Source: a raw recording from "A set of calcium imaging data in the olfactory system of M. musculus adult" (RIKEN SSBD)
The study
In vivo two-photon GCaMP imaging of the adult mouse olfactory system, from sensory neuron cell bodies to their axon terminals and mitral/tufted cells. The collection was made to compare activity during nasal airflow (natural breathing, artificial sniffing or continuous flow) and during odors at several dilutions.

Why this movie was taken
It is one trial of a series on mechanosensory (airflow) responses, imaging olfactory sensory neuron cell bodies in the olfactory epithelium of a living mouse. Site and use of an odor (identity unknown) are inferred from a folder name; GCaMP variant is not recorded. Artificial sniffing runs at one cycle per 0.6 s (inferred). Stimulus times are not recorded; odor onset at about 49 s is inferred from signal timing in sampled trials of this series. Both panels show the same 509 x 24 µm strip, 0.66 µm per pixel. Top: gray fluorescence, brighter when calcium rises. Bottom: dF/F against the mean of 42-47 s (black no change, red +18%, yellow +48%, white +90% or more, blue -15%, cyan -30%), 3 µm blur, detector offset not subtracted. 282 frames, 0.106 s apart, each the mean of 3 scans, cover 30.0-59.8 s of a 60 s recording. No motion or bleaching correction; airflow may move the tissue.

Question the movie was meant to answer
Does calcium in individual sensory neuron cell bodies change during artificial sniffing and around the presumed odor period, and if so, where and when?

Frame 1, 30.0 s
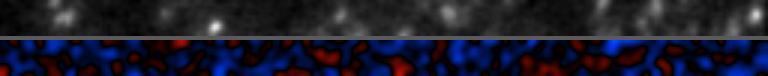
These are olfactory sensory neurons in the nasal epithelium of a living mouse, seen through GCaMP in their cell bodies. Each is a bipolar cell: a dendrite carries cilia into the mucus, and an axon runs to the olfactory bulb. From other work, an odorant binding its receptor acts through Golf and adenylyl cyclase III to raise cAMP, which opens cyclic nucleotide-gated channels. Calcium entry then opens chloride channels, and the resulting depolarization drives spikes; calcium entering the soma through voltage-gated channels probably provides much of the signal seen here. Some of these neurons also respond to airflow pressure, apparently through the same cAMP cascade, so a sniff alone might excite them. The trial asks which cells follow airflow and which respond around the presumed odor time, about 49 s.

At present the population looks close to its resting state. A few scattered, soma-sized spots stand out from a dim background, reflecting higher resting calcium, more GCaMP or better focus; one frame cannot separate these. Relative to the 42–47 s reference, small rises and falls form a patchwork that does not match the bright cells, which fits photon noise better than coordinated firing. Whether any neuron is locked to the 0.6 s sniff cycle cannot be judged yet.

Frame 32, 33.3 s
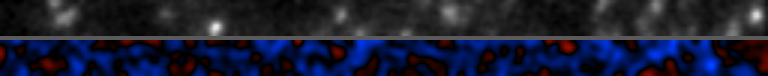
The sensory neurons stay at rest over these 3.3 s, with no cell body showing a calcium rise that lasts. The same somata remain the brightest at nearly constant intensity, so their brightness is a standing property (GCaMP level, resting calcium or focus) and not the tail of a recent burst, which would have faded. The small rises and dips relative to the reference rearrange within about half a second and do not stay with particular cells. After a real burst, a soma must pump its calcium out and GCaMP must release it, which usually takes several hundred milliseconds or more, so these patches still look like noise. A faint, widespread lift near 30.5 s is gone by 31.1 s, too brief and diffuse to call a response.

If artificial sniffing is already running, it is not driving a large, sustained calcium build-up in these neurons. Small rises locked to each 0.6 s cycle remain possible, and testing for them would require averaging each soma over many sniffs.

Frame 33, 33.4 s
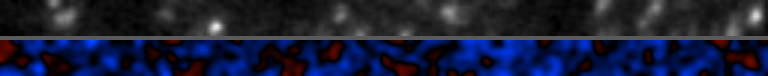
The sensory neurons stay at rest across this 0.1 s step: the same somata hold their brightness, and none begins a calcium rise. In the dim tissue between the brighter cells, small patches slightly above reference vanish or shift within one frame. That is too fast for real calcium signals, since GCaMP usually takes several hundred milliseconds to release its calcium after a burst, so this supports the earlier reading of photon noise.

In both frames, more of the strip lies slightly below the 42–47 s reference than above it. The population may therefore sit at a marginally lower calcium level now than later, but a small drift in focus or tissue position would look the same, and the difference is not concentrated in identifiable cell bodies. One step covers only about a sixth of the inferred sniff cycle, so it cannot show whether any neuron follows airflow.

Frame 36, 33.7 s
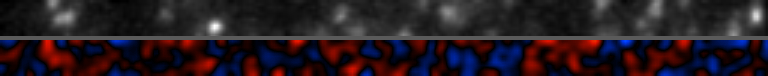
No single olfactory sensory neuron begins a clear response, but the strip as a whole drifts from mostly slightly below reference to a mixture with more weak rises by 33.7 s. The drift builds over about 0.3 s and spans dim tissue as well as cell bodies, while the brightest somata keep nearly the same intensity. An odor-type response would instead pick out particular cells, because each mature neuron typically expresses one receptor type.

A small calcium rise shared by many neurons and out-of-focus processes, as airflow might produce, is possible. A slight axial tissue movement with the nasal airflow, or a fluctuation in overall signal, would look the same. The 0.3 s rise would fit within one inferred 0.6 s sniff, but one upswing does not show locking to it.

This corrects my earlier suggestion of a lower standing calcium level: the deficit largely disappeared within three frames, so it was a passing fluctuation.

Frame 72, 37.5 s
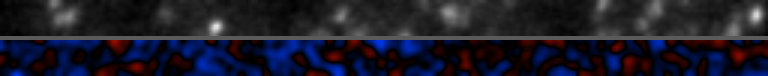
The sensory neurons remain at rest for another 3.8 s, about six inferred sniff cycles, and no cell body starts a calcium rise that lasts. The bright somata keep nearly the same intensity. The weak, widespread lift at 33.7 s has broken up by 34.3 s, so it did not start a sustained response. A patch of dim tissue between the brighter cells stays mostly below reference until about 36.3 s, then becomes mixed. It has no soma outline and is barely beyond the flicker, so noise or slight tissue movement explains it at least as well as falling calcium.

The epithelium itself is already moving with a rhythm. It shifts sideways by about 0.1 µm every 0.6 s, the inferred sniff period, so artificial sniffing is probably running and the airflow is nudging the tissue. It produces no visible calcium build-up from cycle to cycle. A small calcium rise within each sniff is not excluded, but this movement would imitate one by carrying cell edges back and forth, so brightness alone cannot show that a neuron follows airflow.

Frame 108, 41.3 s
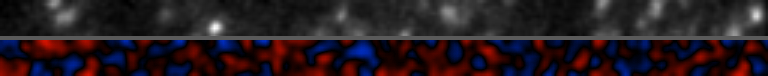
The sensory neurons stay at rest up to 41.3 s, and no cell body holds a calcium rise for more than a frame or two. Small soma-sized rises, such as one in dim tissue near 38.8 s, vanish at once. That is flicker rather than a burst with a decaying tail.

The strip as a whole brightens and dims by 1–4%, across cell bodies and dim tissue alike, with its highest brief peak near 39.6 s. These changes are not random: they follow two rhythms, one of about 0.6 s that matches the inferred sniff and the sideways tissue shift, and one of about 0.9 s, perhaps the animal's own breathing. Receptor-specific firing would pick out particular cells, so movement of the epithelium through the focal plane is the more likely cause. A weak calcium change shared by all neurons would look similar and is not excluded.

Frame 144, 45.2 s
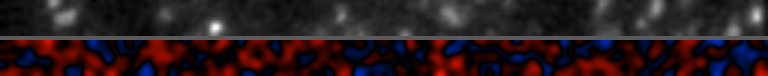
The sensory neurons stay at rest up to 45.2 s, about 4 s before the presumed odor. The same bright somata hold nearly constant intensity, and none carries a lasting rise. From 42 s the cells are being compared with a mean that includes these frames, so values near zero are expected; what remains is the range of fluctuation a real response must exceed in size and duration.

The strip keeps brightening and dimming as a whole, reaching about 4% above reference near 43.4 s and about 2% near 42.2 and 45.2 s, across cell bodies and dim tissue alike. The same two rhythms, near 0.6 s and near 0.9 s, continue. The faster one goes with the sideways tissue shift, so it is probably the artificial sniff moving the epithelium; the slower one is perhaps breathing. Neither builds calcium in any particular cell over these cycles.

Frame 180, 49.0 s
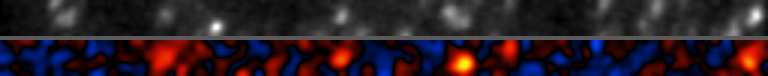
Several olfactory sensory neurons now begin to take up calcium almost together, the first cell-restricted change in this trial. The population is still at rest through 48.3 s. The responding member of a touching pair of somata leads: it rises from about 48.5 s, reaches about 25% at 48.7 s and about 50% by 49.0 s. Three other somata follow at 48.8–49.0 s and stand at roughly 20–30%, and a fainter site beside the touching pair reaches about 20%. The brightest soma and most of the tissue between stay near reference. Tissue movement would usually pair rises with dips and disturb the brightest soma too, so it is a weaker explanation.

Sparse, near-synchronous recruitment fits odor reaching cells whose receptors bind it, with cAMP-gated current driving spikes and somatic calcium entry. The unequal sizes partly reflect the staggered start. The odor time is itself inferred from such signals, so the match is not independent proof. The 0.6 s tissue rhythm has been running since the recording began without raising these cells. Once the movement shared across the strip is discounted, no soma keeps a rhythm at that period above its noise, about 1%, so any sniff-driven calcium change before this onset is small or shared by all cells.

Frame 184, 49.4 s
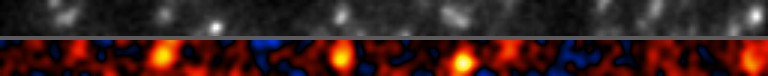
The same few sensory neurons keep accumulating calcium, so entry still exceeds pumping and this is a sustained response rather than flicker. Two cells climb steadily from roughly 25% to about 45–50% above reference. The strongest, one member of a touching pair of somata, goes from about 50% to perhaps 80–90% by 49.3 s, then levels off or dips slightly, while its partner barely changes. The cell at the strip's end stays near 30–35%. A weaker neighbouring site holds around 20–25%.

The brightest soma remains flat, and the selective rise within a touching pair makes tissue movement still less likely. Continued spiking driven by the cAMP-gated current probably sustains the calcium entry, with slow GCaMP binding smoothing individual spikes. The slower cells started later than the leading one and are still catching up. The response now spans more than one inferred sniff without falling back between cycles, unlike the brief fluctuations that airflow had produced until now.

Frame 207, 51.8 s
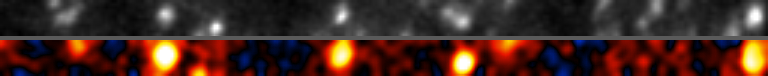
The responding sensory neurons keep gaining calcium for another 2.4 s, about four inferred sniff cycles, so this is sustained drive rather than a single burst. The responding member of the touching pair reaches the display ceiling (90% or more) by about 50.3 s, so its levelling at 49.4 s was only a pause. The other three strong cells start near 35–50% and climb more slowly, two reaching about 90% by 51.0–51.4 s and the cell at the strip's end 80–90% by about 51.3 s.

More cells join weakly. A dim site near the brightest soma rises to roughly 30–40% from about 50.3 s, the site beside the touching pair persists at 25–45%, and one beside a dim cluster of somata reaches 20–30%. The brightest soma changes by no more than about 5%, hardly beyond its noise.

Continued cAMP-gated current and spiking probably keep calcium entry ahead of extrusion, with slow GCaMP release adding to the build-up; later climbs may reflect weaker receptor activation. No adaptation is visible yet. The 0.6 s tissue rhythm continues at about the same size as before onset, so the sniff did not visibly change, which favors odor; an undetected change in airflow remains possible.

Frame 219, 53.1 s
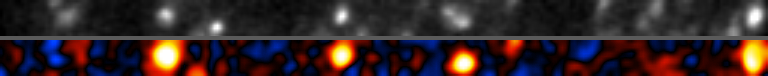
The responding sensory neurons have stopped climbing, so calcium entry and extrusion are roughly balanced about 4 s after onset. The responder near the brightest soma stays at the display ceiling, which could hide further gain, and the responding member of the touching pair remains near it. The isolated middle cell and the cell at the strip's end hover around 75–90% and slip by some 5–10% after about 52.4 s, so their extrusion has probably begun to edge past entry.

The weaker sites, near the brightest soma, beside the touching pair and beside the dim cluster of somata at the other end, ease from roughly 25–45% to 10–35%, unevenly. The dim tissue does not fall with them once its rhythmic flicker is averaged, so this decline belongs to the sites themselves. Two places move the other way: the brightest soma, flat until now, averages about 5–10% above reference, and a dim soma-sized site further along holds about 10–15%. Both are close to the noise.

Continued transduction current and spiking probably maintain the plateau; calcium–calmodulin feedback on the cAMP-gated channels, known from other work (PMC7198493), may limit it. No dip repeats over these two inferred sniff cycles, although slow GCaMP release could smooth any sniff-locked spiking.

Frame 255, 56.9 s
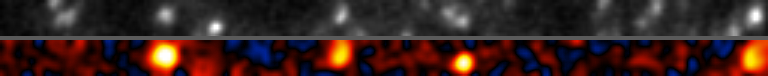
The responding sensory neurons are now slowly losing calcium while staying well above rest, so extrusion has clearly edged past entry. From 53.8 to 56.3 s all four strong cells sink: the responding member of the touching pair from about 85% to 60%, the middle cell and the cell at the strip's end from roughly 65–80% to 55–60%. The responder near the brightest soma leaves the display ceiling intermittently from about 55.0 s. At 56.9 s it and the touching-pair responder brighten again, but much of the dim tissue lifts too, so renewed firing is doubtful; the other two stay low despite that lift. The weak sites beside the touching pair, beside the dim cluster and near the brightest soma all sink to about 5–20%.

The brightest soma has risen, not fallen: it now averages about 10% above reference, as does the dim soma-sized site further along. A weak, slow calcium rise in these two cells is possible; a change in focus is the alternative. Their rise makes bleaching a poor explanation for the responders' decline.

Adaptation, probably through calcium feedback on cAMP-gated channels and cAMP synthesis, could reduce spiking; falling odor concentration would look similar. The gradual fall, some 4–9% of reference per second, argues against an abrupt, complete stop in drive.

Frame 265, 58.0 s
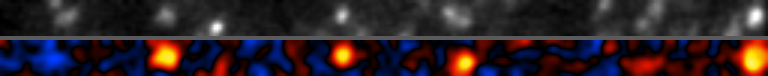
The four strongly responding sensory neurons still hold raised calcium about 9 s after onset, and their declines now diverge. The touching-pair responder drops from about 80% at 56.9 s to around 60% within 0.1–0.2 s and eases toward 50%, so its brightening was not renewed firing. The middle cell and the cell at the strip's end flatten near 45–60%. The responder near the brightest soma dims, returns to about 90% at 57.8 s, then falls to roughly 55%. Both of its peaks coincide with lifts in dim tissue and lie about 0.9 s apart, the same slower rhythm the whole strip has shown since before the response, so tissue movement, perhaps breathing, explains them better than 0.6 s sniff-locked firing.

Had spiking stopped at about 54 s, calcium extrusion and GCaMP release would probably have brought these cells closer to rest, so weaker, partly adapted drive probably continues. Slow clearance could also contribute. A dim soma-sized site toward the strip's end holds a weak rise of about 10–15%; single frames barely exceed flicker, but it has now lasted several seconds, so a small sustained response is plausible. The brightest soma stays about 10% above reference. The dip over a dim cluster at the other end comes and goes and is not convincing inhibition.

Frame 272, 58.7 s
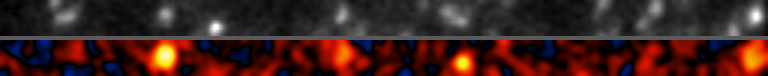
The four strongly responding sensory neurons keep their calcium well above rest about 10 s after onset, but not all are holding: the touching-pair responder, now near 45–50%, and the responder near the brightest soma are still losing calcium on average, while the middle and end cells change little. The responder near the brightest soma climbs from roughly 55–60% to about 75–85% by 58.6–58.7 s, while the touching-pair responder dips to about 45% and recovers. The middle cell holds near 45–55%, then drops to about 30% within one frame, and the cell at the strip's end sinks to about 40% from 58.6 s.

The middle cell's drop is faster than calcium extrusion and GCaMP release would usually allow. It also comes as dim tissue lifts across the strip, so slight tissue or focus movement probably contributes. The rise near the brightest soma joins that lift, about 0.9 s after its previous peak. That points to the strip's slower shared rhythm, perhaps breathing, more than 0.6 s sniff-locked firing, although renewed spiking in that cell is not excluded. The brightest soma stays about 10% above reference and does not follow these lifts.

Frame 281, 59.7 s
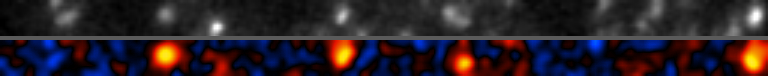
The four strongly responding sensory neurons keep raised calcium until just before the recording ends, about 11 s after onset, so some drive or slow clearance still holds them above rest. At 59.7 s all four sit roughly 40–50% above reference while much of the dim tissue lies slightly below it, so the elevation is confined to responding cells. The middle cell regains about 50% within one frame, so its drop at 58.7 s, like the end cell's dip, was probably movement.

The responder near the brightest soma falls from about 80% to 55%, peaks again near 75% at 59.5–59.6 s, then drops. This is about 0.9 s after its previous peak, and the middle and end cells dip as it peaks. Opposite changes, in step with the strip's shared rhythm, fit a recurring tissue shift, perhaps breathing, better than sniff-locked firing. The brightest soma's weak rise, 10–15%, does not follow that rhythm and has lasted several seconds, so a slow calcium rise there is plausible; a lasting focus change is the alternative.

The trial therefore shows sparse, sustained activation near the presumed odor time without a clear sniff response; falling odor and adaptation remain unseparated.

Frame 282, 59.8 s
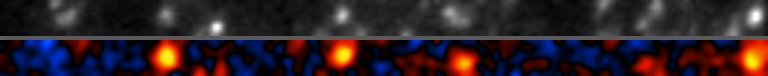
The four responding sensory neurons end the recording with their calcium still raised. Over this last 0.1 s, three of them hold near 50% above reference. The touching-pair responder slips to about 35–40%, a drop within its recent flicker, so no new phase of the response begins. The brightest soma stays slightly above reference, by about 10%, as it has for several seconds; the break-up of this rise in one frame is within its flicker.

The weak site toward the strip's end goes from about 10% to 20%, with a dip along its border. One frame of paired rise and dip fits a small tissue shift, but the site has averaged 10–15% for several seconds, so weak, slow activity in a cell there is plausible.

Calcium has not returned to rest about 11 s after onset, so partly adapted drive probably continues, with slow clearance possibly contributing. The recording stops before recovery, so it cannot show whether these cells return fully to rest, or whether falling odor or adaptation caused their decline.

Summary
Olfactory sensory neurons convert odorant binding into cAMP, channel opening, depolarization and spikes (known from other work); GCaMP here reports the resulting somatic calcium. From 30.0 to 48.3 s the population stayed at rest. The epithelium shifted sideways by about 0.1 µm every 0.6 s, and the strip's brightness followed this rhythm and another of about 0.9 s, probably artificial sniffing and perhaps breathing moving the tissue. The responding member of a touching pair began taking up calcium at about 48.5 s and neared 90% above reference by 49.7–50.3 s; three other neurons began at 48.8–49.0 s and reached roughly 80–90% by 51.0–51.8 s. Three weaker sites rose to about 30–40% and faded. The middle and end cells began slipping after about 52.4 s, the others after about 53–55 s, to roughly 40–55% by 59.8 s, with fluctuations that partly reflect tissue movement. The brightest soma did not fall but rose slowly by about 10%, arguing against bleaching. Continued, weakening transduction probably sustained the response, with slow calcium clearance contributing.

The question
Partly answered. Around the presumed odor period, calcium clearly rises in about four separate cell bodies spread along the strip: quiet at 37.5 s and 48.3 s, rising at 48.5–49.4 s, near peak at 50.3–53 s, and still raised at 56.9 and 59.8 s. Two sister trials show the same cells rising at the same times. Odor is the likeliest cause, since the 0.6 s tissue rhythm keeps its size across the onset, but the odor time was inferred from such signals and a hidden airflow change is not excluded. For sniffing, no soma shows a sustained rise before 48.5 s. Tissue movement at the sniff period is clear, but once it is discounted no soma keeps a 0.6 s rhythm above its noise, about 1%. Smaller responses, or one shared by all cells, cannot be separated from movement.

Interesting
1. One member of a touching pair responds while its partner barely changes. They may express different receptors, or the partner may be immature or have insensitive GCaMP. The difference is fairly certain, the cause is not. An odor panel, forskolin to raise cAMP directly, and receptor sequencing would separate these.

2. The touching-pair responder starts 0.3–0.5 s earlier and peaks about 1 s before the slower cells, which reach similar levels (the display ceiling hides the true peaks). It leads in the two sister trials too, so the order is stable. Receptor affinity or odorant access through mucus could set the delay. Several dilutions with measured odor timing would test it; affinity predicts that delays shorten with concentration.

3. Calcium remains raised about 11 s after onset despite a decline of several percent per second, and two places, the brightest soma and one dim site, rise only slowly, by 10–15%, and do not fall. The slow rises recur in the sister trials, so they are probably real, though a change in focus is not excluded. Persistence could be a lasting stimulus with adaptation, or slow clearance. Longer recordings with a measured odor profile, plus brief pulses to measure clearance, would distinguish them.

